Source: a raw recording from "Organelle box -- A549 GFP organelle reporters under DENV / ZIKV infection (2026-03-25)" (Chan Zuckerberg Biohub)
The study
Live A549 human lung adenocarcinoma cells, each well carrying one GFP-tagged organelle marker, were imaged in 3D every 6 h on a spinning-disk confocal, either uninfected (two wells) or infected with Dengue or Zika virus. The collection allows organelles to be compared across these conditions over time.

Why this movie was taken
It is one field of an uninfected control well (B1), one of 18 uninfected fields with this marker; it was not chosen for what it shows and may be uneventful. Left panel: GFP-tagged NPM1, a nucleolus marker, as a maximum projection that may not span the whole cell depth, shown with gamma 0.7; the brightest parts can saturate. Right panel: label-free phase of the same field, one plane, reconstructed from brightfield. Scale 0.353 µm per pixel; fluorescence is reduced in size. There are only 4 frames, at 0, 6, 12 and 18 h after the first, so cells can move, divide or detach unseen between frames. No correction for bleaching, drift or focus was added. No virus was added to this well.

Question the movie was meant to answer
Without virus, how do the NPM1 signal, the cells' shape and their number look over 18 h, and what, if anything, changes?

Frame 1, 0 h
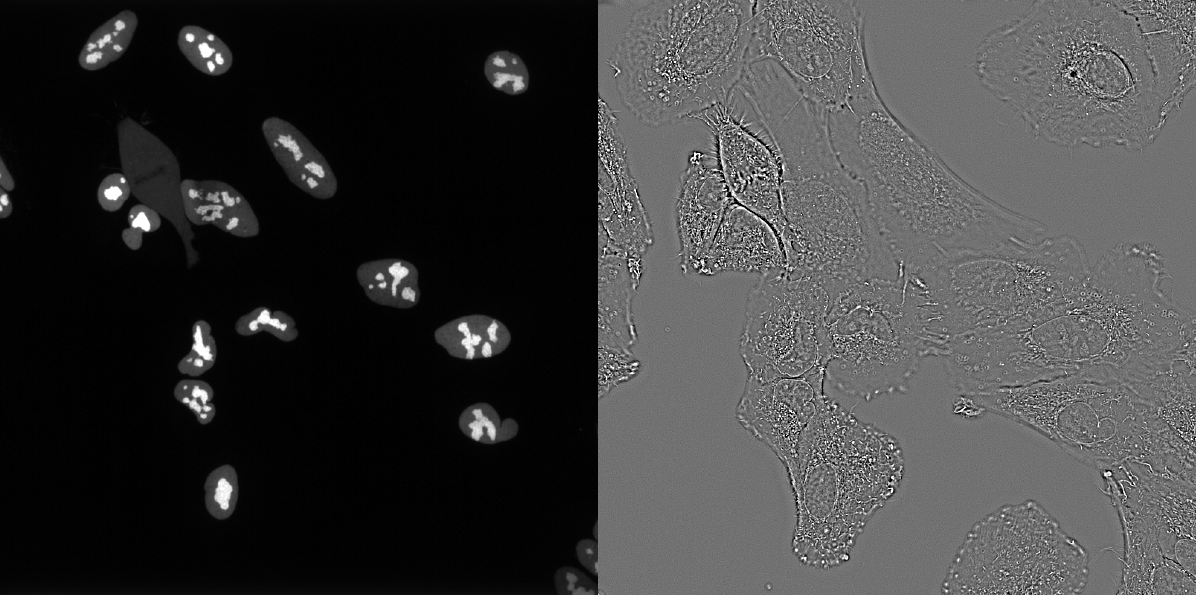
These are A549 lung carcinoma cells, whose nucleoli transcribe rRNA and assemble ribosomal subunits. NPM1 concentrates in the granular component, the outer region where subunits mature, by binding RNA and arginine-rich proteins; it also exchanges with a nucleoplasmic pool. From other work, blocking RNA polymerase I rounds nucleoli up, and several stresses push NPM1 into the nucleoplasm. This uninfected well sets the baseline against which Dengue or Zika effects could be judged.

The population is attached, subconfluent and mostly in interphase. About fourteen whole nuclei hold NPM1 in several irregular, lobed nucleoli over a dim nucleoplasm, with almost none in the cytoplasm, the pattern expected of active ribosome production. Nucleolar number and nuclear shape vary widely, and some nuclei are indented or carry a bud, plausibly reflecting this line's aneuploidy.

One cell differs: NPM1 fills its whole body, without nucleoli or a nuclear boundary, and a darker central band probably marks chromosomes aligned at metaphase. Its sharp phase outline and fine retraction fibres fit a cell pulling in to divide. In mitosis, CDK1 activity shuts down rRNA synthesis and nucleoli disassemble, so this dispersal is probably normal. Two small neighbouring nuclei with compact, bright nucleoli may belong to recently divided cells, but their division was not seen.

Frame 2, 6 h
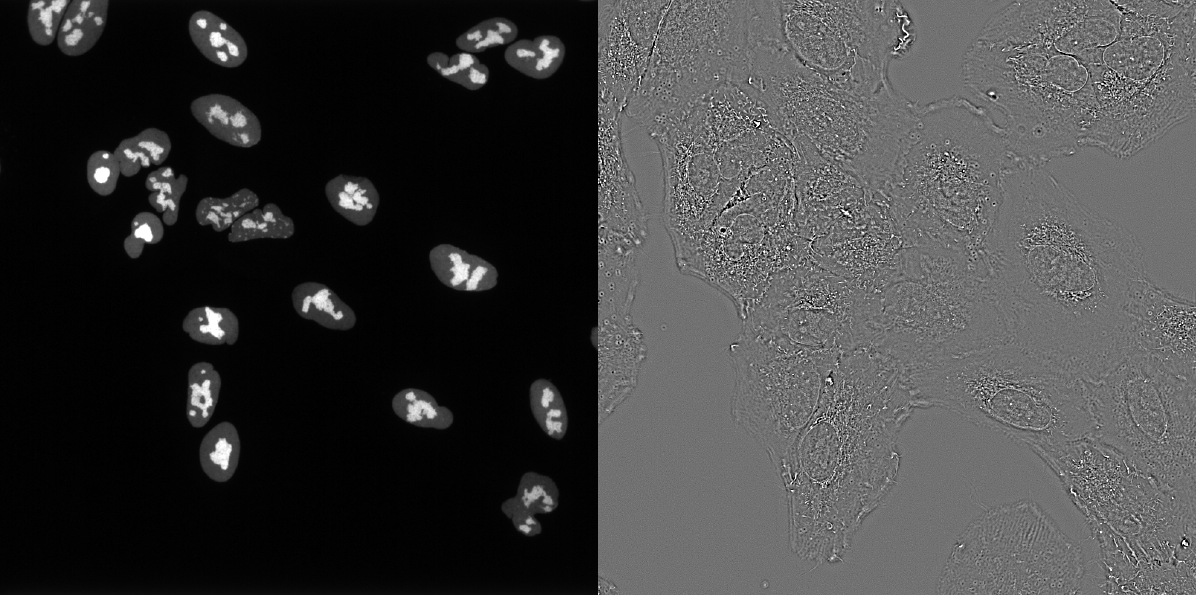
The metaphase cell has most likely finished dividing: its NPM1-filled body and retraction fibres are gone, and the cells there are spread and flat. Two nuclei with rebuilt, irregular nucleoli now lie between the two compact ones and are probably its daughters, though anaphase fell between frames.

A second, later division is suggested by a closely apposed pair of dim nuclei where a large interphase nucleus had been. Many small NPM1 foci surround their irregular nucleoli, and their cytoplasm is as empty of NPM1 as their neighbours'. In other cells, after CDK1 activity falls, NPM1 gathers in prenucleolar bodies and then moves to nucleoli as rRNA synthesis resumes; these foci fit that stage.

Whole nuclei have risen from 14 to 20. The two inferred divisions account for only three of the six, so the rest probably moved in from the edges. Cells have also spread across the upper gap and joined, and bare substrate has shrunk from roughly 31% to 22% of the field. Elsewhere nucleoli remain lobed, without general NPM1 release. The two compact nuclei persist and look larger, from about 112 and 125 to about 136 µm² each. Such matched enlargement suits young sisters growing in interphase, though flattening as their cells spread would look the same.

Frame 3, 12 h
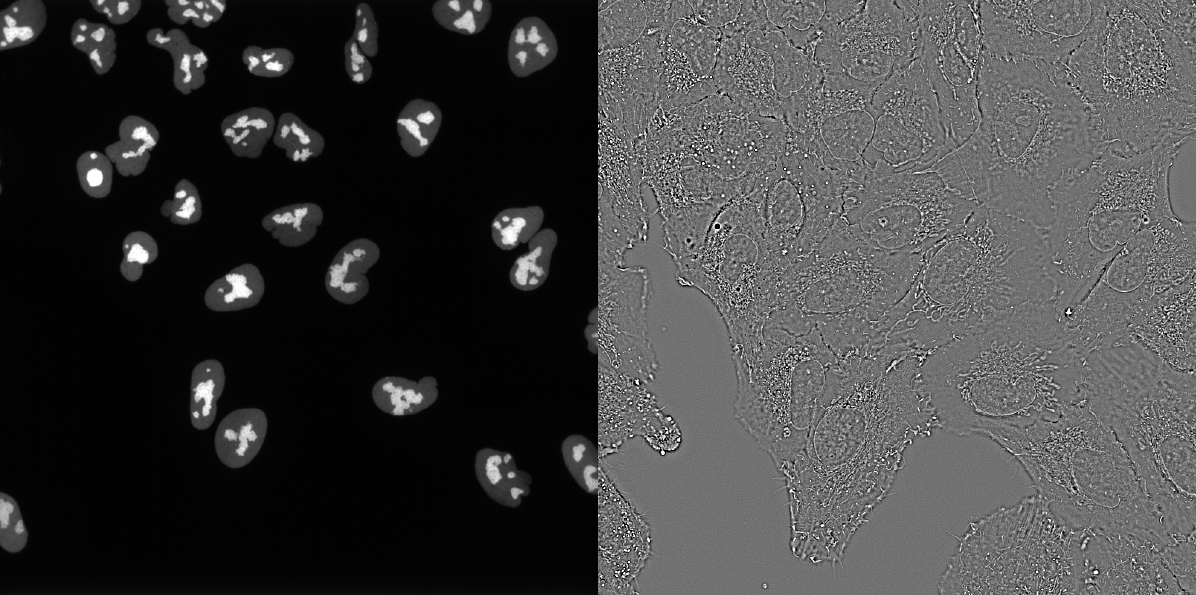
The recently divided cells have apparently finished rebuilding their nucleoli. No nucleus now carries the scattered NPM1 foci seen at 6 h; the likely daughters, though not securely traceable among the shuffled nuclei, hold a few large, lobed nucleoli. This fits prenucleolar material joining nucleoli as ribosome production resumes in G1, but when it finished within the 6 h is unknown.

No cell shows the whole-body NPM1 dispersal of mitosis. Two closely apposed nuclei on the right, and two narrow touching ones near the top, could be new daughters or neighbours brought together by migration. About 22 nuclei are whole and seven more are cut by the edges, against 20 and three at 6 h, so the gain may owe as much to traffic into the field as to division. The cells have closed all but a remnant of the upper gap at the field's right edge, while the lower gaps remain open. Bare substrate has fallen from about 22% to 12%, as expected of a motile, healthy sheet.

The two compact nuclei still hold dense nucleoli, one with its bud, and both have enlarged again in projection, to about 155 µm², while their nucleoli grew too. This favours interphase growth of a matched pair, though spreading may contribute. Elsewhere NPM1 stays nucleolar, and several nuclei are lobed or indented, without signs of general nucleolar stress.

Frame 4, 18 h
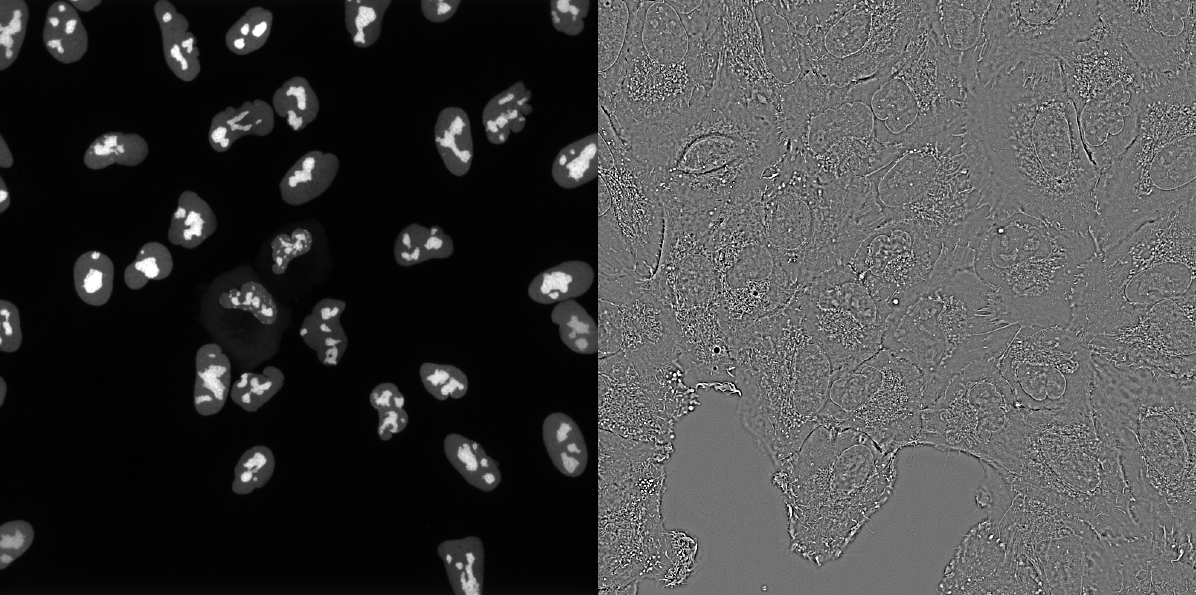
A division has finished between frames, and its likely daughters are now rebuilding their nucleoli. In two neighbouring cells near the centre, NPM1 fills irregular young nucleoli and many small nuclear foci, while faint NPM1 fills their cytoplasm, less so beside the nucleus where organelles crowd. The foci resemble the prenucleolar bodies inferred at 6 h. The cytoplasmic haze is probably protein dispersed in mitosis and not yet fully imported. Both cells are already flat and separate, with continuous nuclear outlines in phase, so early G1 is more likely than telophase. The haze is roughly three to four times stronger in one cell, so probable sisters may be clearing cytoplasmic NPM1 at different rates; the mother cannot be identified.

Whole nuclei stay at about 22, but about 15 more are now cut by the edges, twice as many as at 12 h, so the field is more crowded. The sheet has spread into the lower gaps, which are smaller but still open: bare substrate has fallen from about 12% to 7%. Division and migration both contribute. Other nuclei keep lobed nucleoli. The two compact nuclei, recognisable by their satellite nucleolus and bud, reach about 210 and 180 µm², and their nucleoli have enlarged with them.

Over 18 h, this control therefore shows growth, crowding and mitotic NPM1 cycling, without general nucleolar stress. Cytoplasmic NPM1 around mitosis also occurs without virus, so it should not be taken alone as infection.

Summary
A549 nucleoli make ribosomal subunits, and NPM1 concentrates where those subunits mature. It exchanges with a nucleoplasmic pool and disperses when nucleoli come apart in mitosis. At 0 h most of 14 whole nuclei held irregular, lobed nucleoli. One cell had NPM1 throughout its body around a darker band, probably metaphase chromosomes. By 6 h that cell was gone and two probable daughters had rebuilt nucleoli. A separate close pair carried many small NPM1 foci, resembling prenucleolar bodies after a later division. By 12 h no nucleus showed such scattered foci or whole-cell dispersal. At 18 h two central neighbours combined irregular nucleoli, small foci and a faint cytoplasmic NPM1 haze, stronger in one. They are most likely new daughters in early G1, although their division was unseen.

Whole nuclei numbered about 20, 22 and 22 at 6, 12 and 18 h, while nuclei cut by the edges rose from about 3 to 7 to 15. Division and migration enlarged the sheet: bare substrate fell from about 31% to 22%, 12% and 7%. The upper gap was bridged by 6 h and nearly closed by 12 h, and the lower ones had narrowed by 18 h.

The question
The movie partly answers the question. Without virus, interphase NPM1 stays nucleolar over a dim nucleoplasm of steady brightness in all four frames, with no general release or rounding of nucleoli. The exceptions are the mitotic cell at 0 h and the probable post-mitotic pairs at 6 and 18 h. Cells remain attached, spread into gaps and become crowded. Whole nuclei rise from 14 to about 22; a count leaving out cells cut by two of the four edges gives roughly 17, 20, 24 and 25. Cells crossing the field edge prevent a division rate. Six-hour gaps hide mitosis, possible deaths and most lineages, and saturation in the brightest nucleoli limits intensity comparison. One field cannot represent all the controls, and virus effects cannot be judged without infected wells.

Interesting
1. The 0 h mitotic cell stays elongated, about 45 by 18 µm, with a long tail and retraction fibres. Its probable metaphase plate lies across the long axis, so the spindle would point along it. Incomplete rounding may let cell shape set spindle placement. Mitosis is fairly certain, the consequence is not. Minute-scale imaging with DNA and tubulin labels would test it.

2. The 18 h pair already has sizeable nucleoli while some NPM1 remains cytoplasmic, three to four times more in one cell than the other; the 6 h pair has foci without detectable haze. NPM1 import and nucleolar rebuilding may overlap, with timing varying even between sisters. Another uninfected well also holds neighbouring pairs that combine foci with haze, so this is not peculiar to one field. Confidence is moderate for recent mitosis and low for the order; nucleolar disassembly on entering mitosis is less likely because two flat neighbours match in their foci. Imaging every few minutes with DNA and nuclear-envelope markers would decide.

3. The two nuclei with compact, dense nucleoli persist to 18 h and enlarge in projection, from about 112 and 125 to about 210 and 180 µm², as their initially small, sharply outlined cells spread. Their nucleoli enlarge too, staying near a quarter of nuclear area. Sisters born shortly before filming and growing through interphase would do this. Flattening could produce the same areas, and the compact shape may be a separate difference in rRNA synthesis. Confidence is moderate for the enlargement and low for its cause. Tracked nuclear volumes, micropatterned spreading and nascent-RNA labelling could separate these.

